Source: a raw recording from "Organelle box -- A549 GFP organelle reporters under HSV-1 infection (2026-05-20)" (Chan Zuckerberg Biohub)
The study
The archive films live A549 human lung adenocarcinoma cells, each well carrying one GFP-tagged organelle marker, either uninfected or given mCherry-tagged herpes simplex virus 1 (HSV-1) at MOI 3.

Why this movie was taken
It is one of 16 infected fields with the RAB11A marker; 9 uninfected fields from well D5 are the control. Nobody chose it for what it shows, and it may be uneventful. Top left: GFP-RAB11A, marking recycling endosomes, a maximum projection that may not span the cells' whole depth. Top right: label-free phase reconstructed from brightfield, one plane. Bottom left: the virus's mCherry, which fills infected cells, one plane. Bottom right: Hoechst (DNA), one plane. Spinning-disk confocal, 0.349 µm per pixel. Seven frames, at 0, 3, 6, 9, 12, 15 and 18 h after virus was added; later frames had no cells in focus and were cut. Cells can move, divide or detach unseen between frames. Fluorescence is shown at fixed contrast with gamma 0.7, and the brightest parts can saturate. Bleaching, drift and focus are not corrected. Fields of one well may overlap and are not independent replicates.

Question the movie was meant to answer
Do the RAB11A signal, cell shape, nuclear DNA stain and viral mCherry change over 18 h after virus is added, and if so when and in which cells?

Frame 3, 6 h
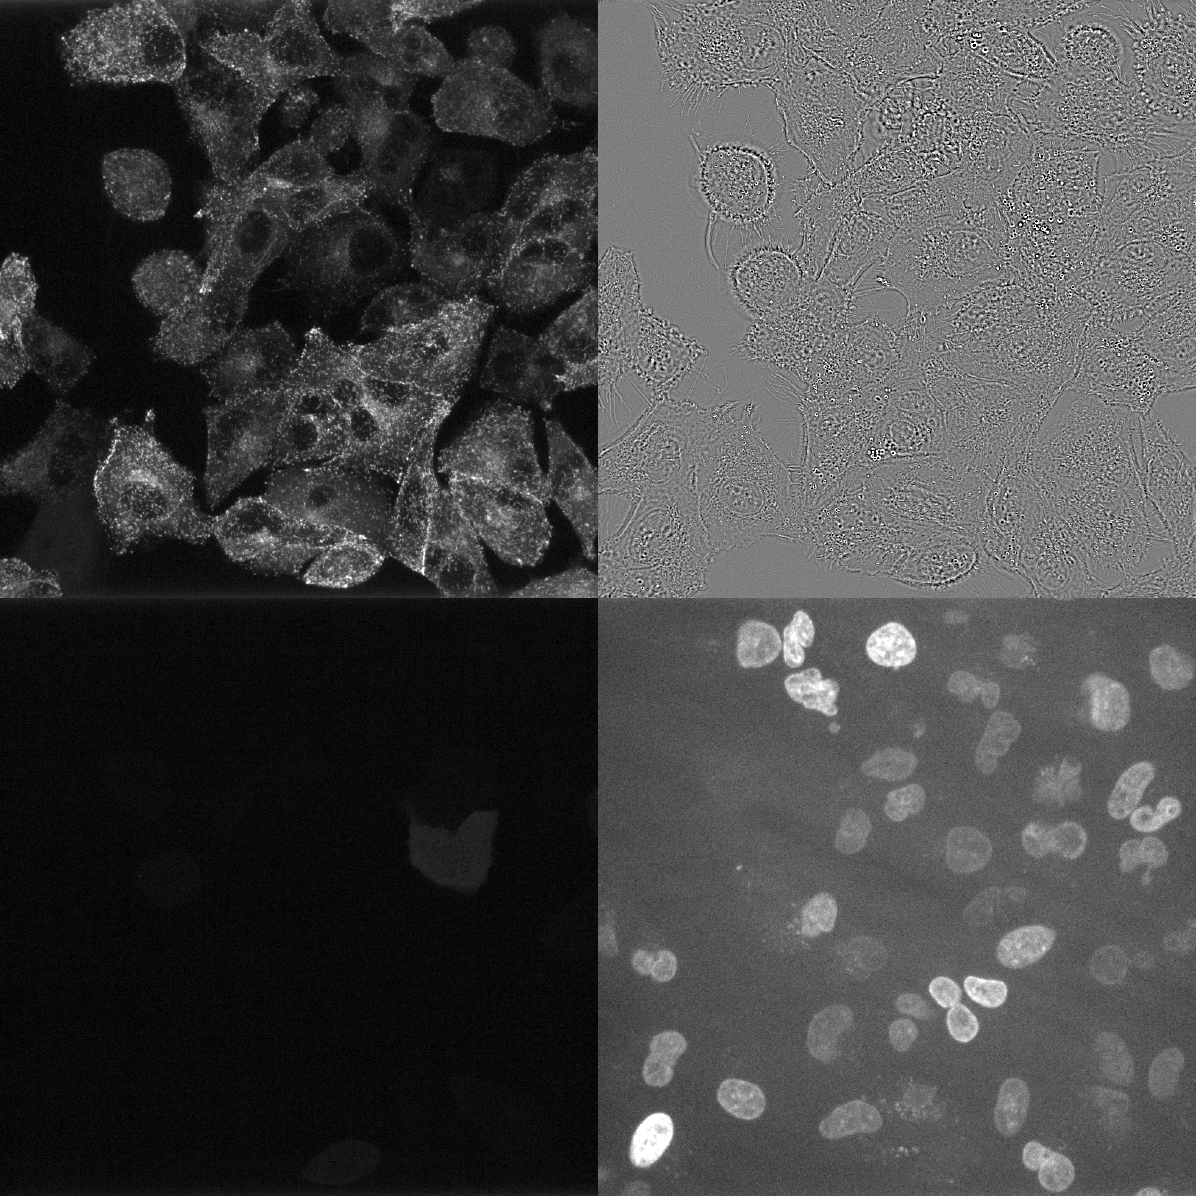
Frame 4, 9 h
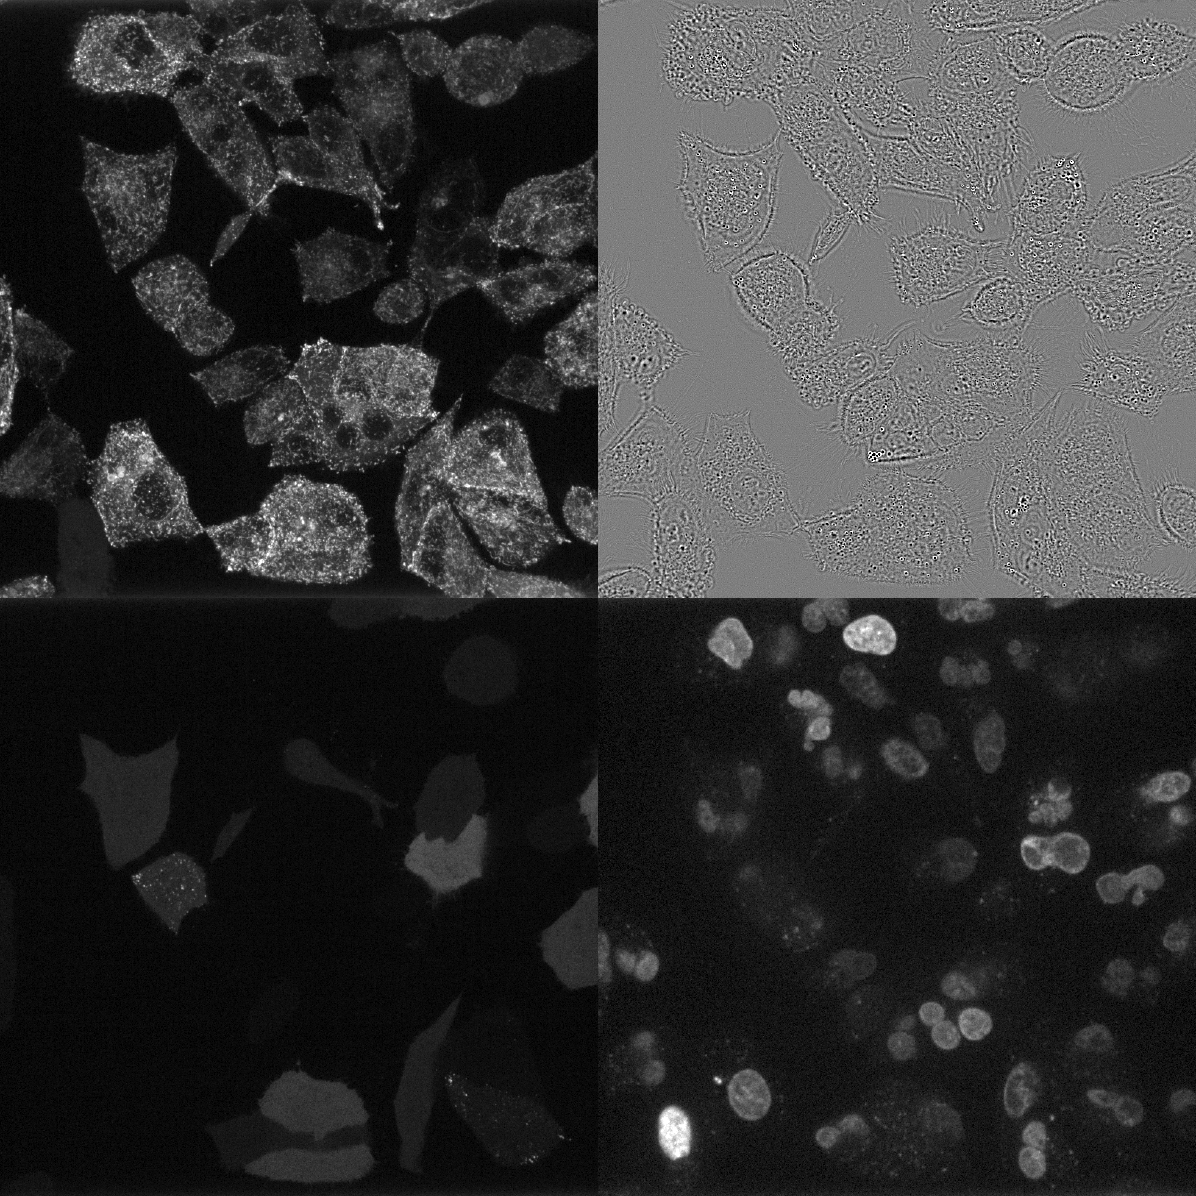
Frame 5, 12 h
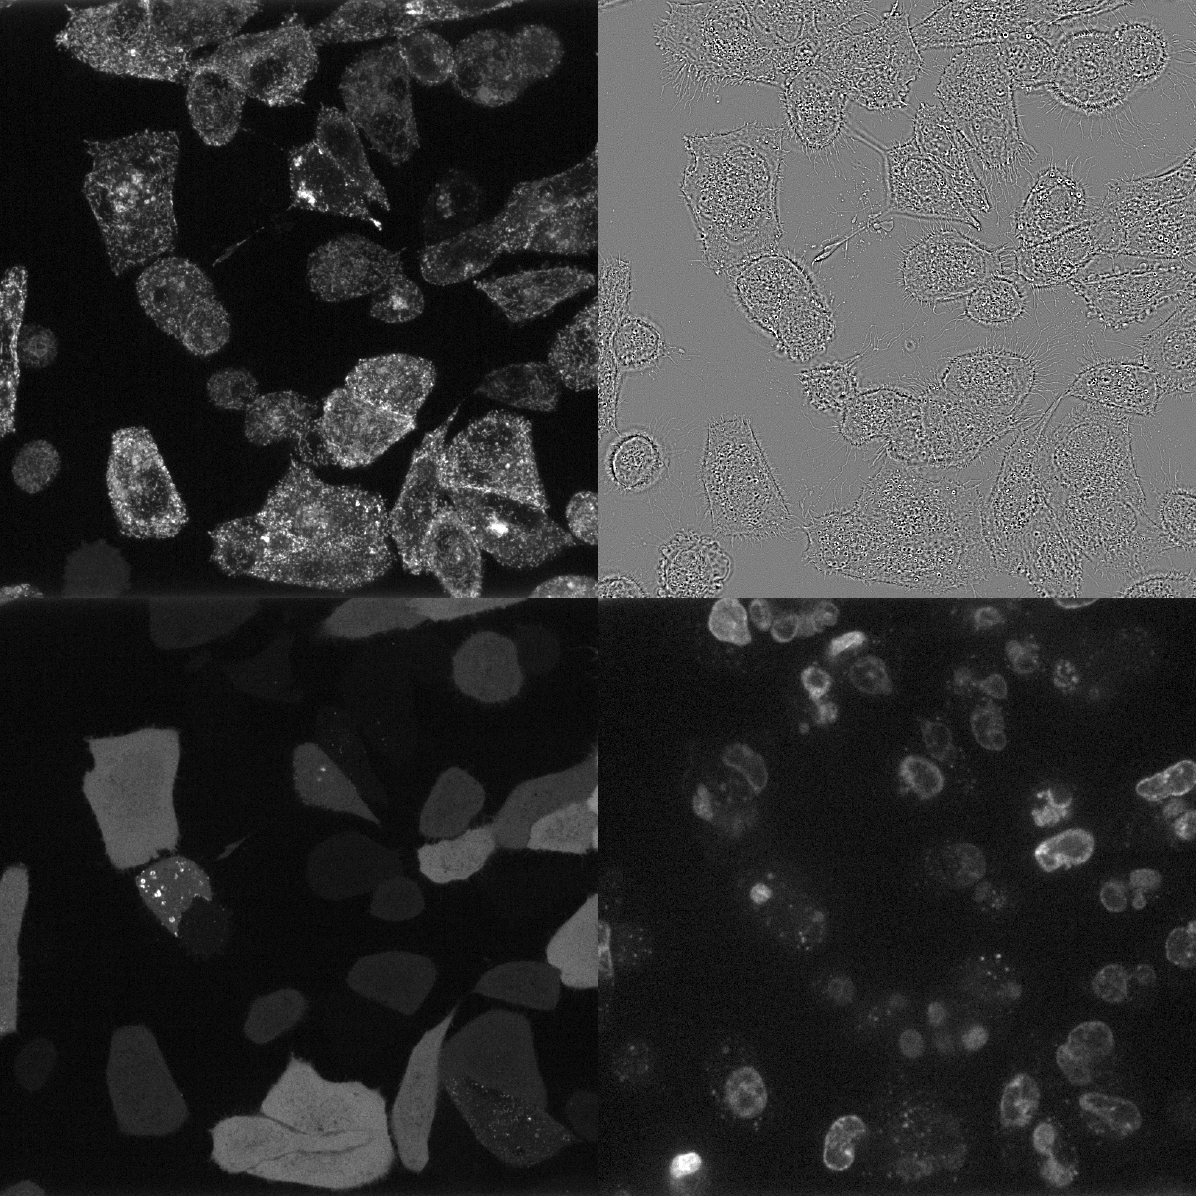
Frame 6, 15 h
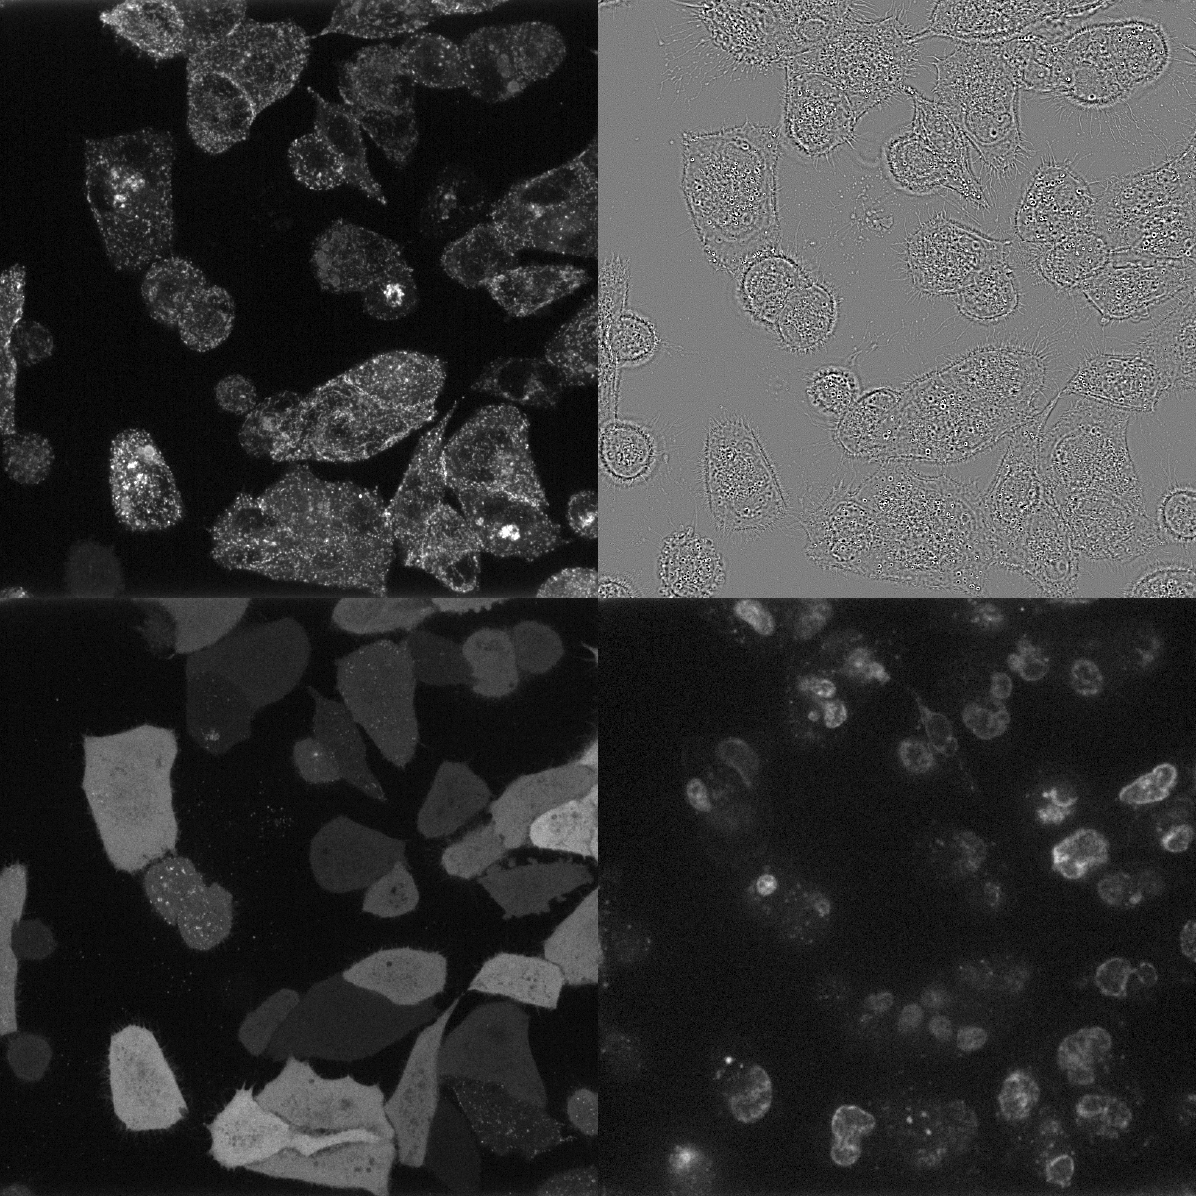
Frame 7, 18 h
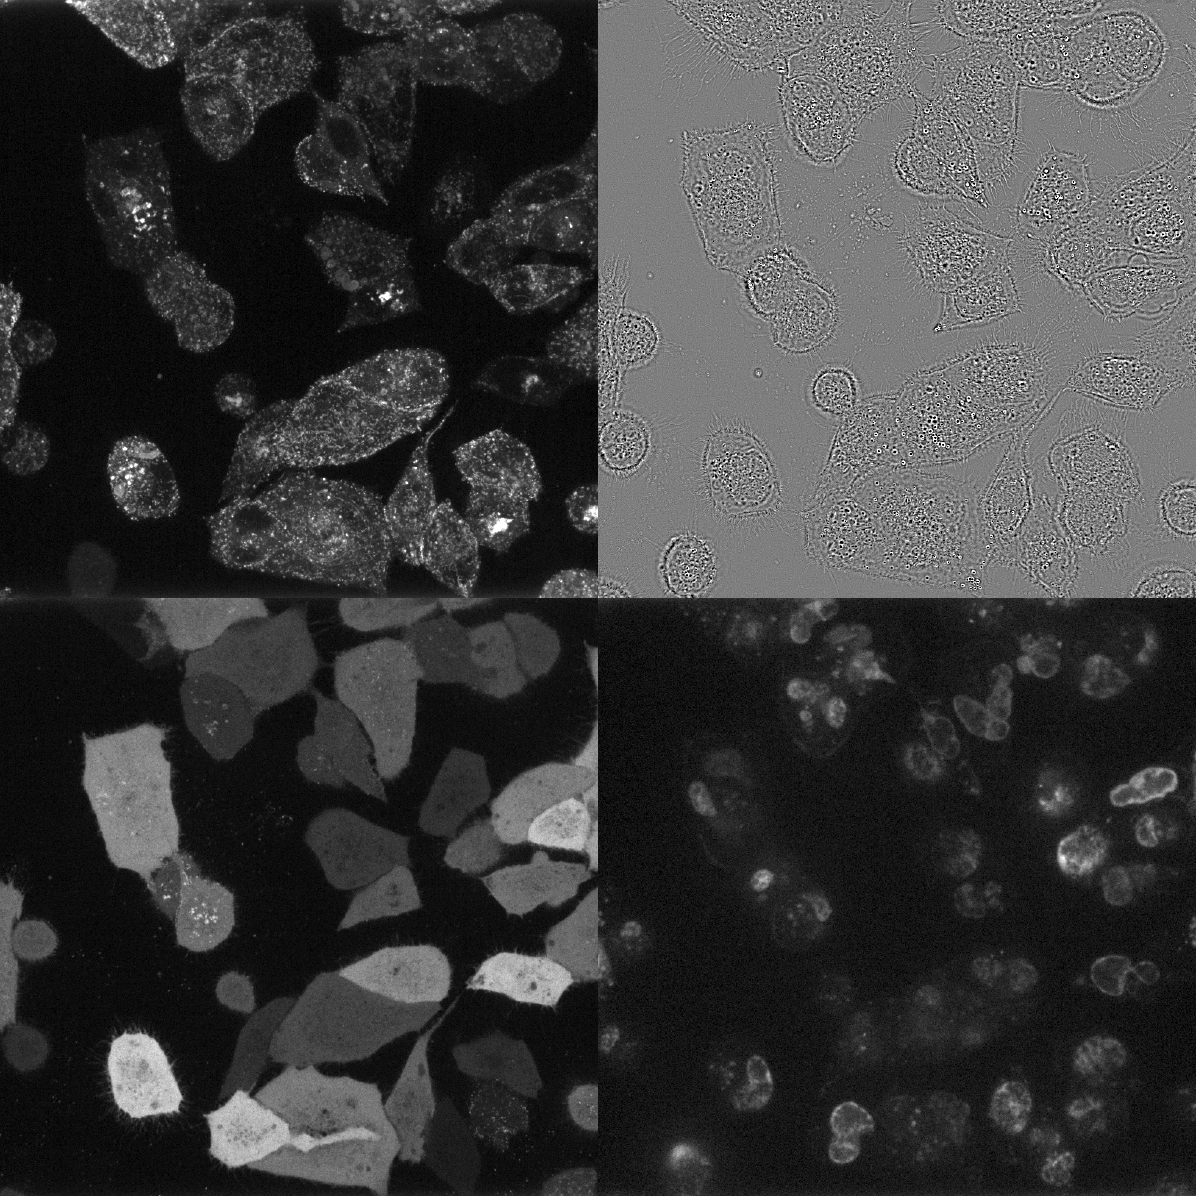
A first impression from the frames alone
Cells round before the viral reporter is obvious, and rounding can reverse. Seen: one edge cell is round with only a trace of mCherry at 6 h and appears respread and clearly positive at 9 h. Another compacts while dark at 12 h, has a trace at 15 h and is strongly positive at 18 h. Two positive cells respread at 18 h. Inference: entry or immediate-early activity may transiently release adhesion or raise contractility, uncoupled from later reporter accumulation. mCherry maturation delay and the reporter's promoter timing could account for part of the lag. Tracking the first cell across 3 h gaps is only moderately secure.

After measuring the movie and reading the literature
Infected cells shrink before their marker shows
In all four herpes-infected fields examined, lung cells had pulled in before most of them visibly made the virus's red marker, and at least two single cells later flattened out again, although round cells also spread out in the uninfected wells.

The claim that cells pull in before the viral marker is obvious holds in 4 of 4 infected fields and 0 of 2 controls. The claim that rounding can reverse rests on 2 clear infected cells, and uninfected cells do it too.

Tests missing first. No mock or inactivated inoculum, immediate-early reporter or dense imaging exists here, so cause and mechanism are untested. The one available test of specificity went partly against the idea: in D5_0 two round uninfected cells later spread, and in D5_5 a cell compacted at 6 h and had spread as two daughters at 9 h, with a metaphase plate in between. I have no rates for either condition.

In the main movie the edge cell fell from 9346 to 4415 px between 3 and 6 h with red signal only 1.6 grey levels above background, then covered 8213 px at 9 h and 10769 px at 12 h as mCherry rose to 27 and 72. Retraction processes at 6 h reach to the corners it occupies at 9 h, so it is probably one cell. It emerged as one cell with a multilobed nucleus as before, which argues against ordinary division, though its DNA was out of plane at 6 h. The small cell shrank from 5056 to 2043 px by 12 h while dark, and was bright at 18 h, still round. A binucleate cell in C5_5 rounds and respreads. A C5_11 pair may have fused.

At field level, GFP coverage fell by 6 h in every infected field while only 2-10% of covered area was plainly red, and rose in both controls. Phase agrees in direction by 6 h but with smaller falls, so part of the GFP fall may be dimming or lost cells. By 18 h 92-100% of covered area was red, so most early shrinkers were probably already infected (inference). Reporter lag is a sufficient account of the order: the promoter is not stated and mCherry needs time to mature (established knowledge). The data do not show that contraction precedes viral gene expression.

Display scaling cannot make these shape changes, which appear in phase. The projection limits us to footprint.

Nearest opened paper: PMC7948757, where HSV-1 rounding begins as a late red reporter appears. PMC6249643 reports shrinkage and recovery for vaccinia and no volume oscillation for HSV. What is left as new is a few respreading HSV-1-infected A549 cells, not shown to be caused by virus. One well per condition.

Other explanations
1. Reporter lag: viral genes were already on and red protein lagged. About 70% as the account of the order of events; compatible with the main explanation. For: maturation time, promoter not stated, trace of red in the round edge cell. 
2. Respreading is normal A549 behaviour, not viral: about 45%. For: in D5_0 two round cells at 0 h (one 3324 px, circularity 0.90; one 5226 px, 0.79) spread by 3 h and by 9-12 h without obvious mitosis; the first appears rounder again in phase at 9 h; their initial roundness may be late settling. Against: the edge cell rounded amid field-wide retraction. 
3. Mitotic rounding of the edge cell: about 12%. For: D5_5 has a compact cell at 6 h with a metaphase plate and retraction fibres, spread as two daughters at 9 h, showing that this rival makes the same shape sequence within 3 h. Against: one cell, not two, at 9 h, with a multilobed nucleus both before and after. Its 6 h DNA is out of the Hoechst plane and background is high in that frame, and failed division would also leave one multilobed nucleus. 
4. Different cells at 6 and 9 h: about 8%; footprint match argues against. 
5. Handling or well effect in C5: about 15%; one well per condition, no mock. 
6. Fusion or overlap: two round C5_11 cells at 12 h (2450 and 3587 px) form one outline at 15 h (7989 px). Not for the isolated edge cell. 
7. Detached cells explaining part of the coverage fall: contributes, size not measured.

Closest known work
PMC7948757 (opened, passages), nearest: HSV-1 with eYFP-ICP0 and gC-mCherry in fibroblasts. Cells usually start to round in stage 3, when late gC-mCherry appears, and are rounded in stage 4. Same: infection-linked rounding in live cells, asynchronous at MOI 3. Differs: rounding placed at, not before, the red reporter; passages read mention no cell respreading. Left as new: only possible single-cell respreading in A549. 
PMC6249643 (opened, passages): vaccinia, but not HSV or rhinovirus, induced volume oscillations; HSV-1-GFP cytopathic effect from 8-10 h (HeLa, MOI 10). Same: viral shrinkage with recovery. Differs: other virus; we measured footprint, not volume. 
PMC5850386 (opened, passages): alphaherpesvirus cytoskeleton review; US3 and PAK2 in stress-fibre breakdown. Mechanism lead only. 
PMC5425256 (not opened, abstract): vaccinia F11 causes ROCK-dependent contraction from 2 h. 
PMC5671993 (not opened, abstract): HSV-1 gene-expression onset can vary by more than 3 h between cells.

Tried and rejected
Rates: automatic counts of isolated round cells found the edge cell but too few others because cells touch. So I have no rounding or respreading rate for infected or control wells, and the first reader's refutation test (equal rates) is not settled. 
Control cells: single-cell rounding or respreading is present without infection. This counts against infection specificity. Area tracks of these cells failed after 0 h because they touched neighbours; later shapes were read by eye. 
Population recovery: phase coverage rises after its minimum in 3 of 4 infected fields (0.593 to 0.693, 0.698 to 0.749, 0.582 to 0.670) but not clearly in the main field, and GFP alone shows no sustained rise in any. Debris and red halos could cause the phase rise; no recovery claimed. 
At 3 h the retraction is weak: GFP falls in 4 of 4 infected fields but phase falls in only 1 of 4. 
Z-values in a check treat pixels as independent and are not significance tests. 
Artefacts: gamma 0.7 display and fixed contrast cannot make a shape change, and the phase channel shows it without fluorescence. GFP dimming could shrink a thresholded GFP mask; the 0-6 h fall holds at three thresholds and, smaller, in phase. A maximum projection gives footprint, not volume. mCherry and Hoechst are one plane, so a faint or out-of-plane signal can be missed. Frames are 3 h apart.

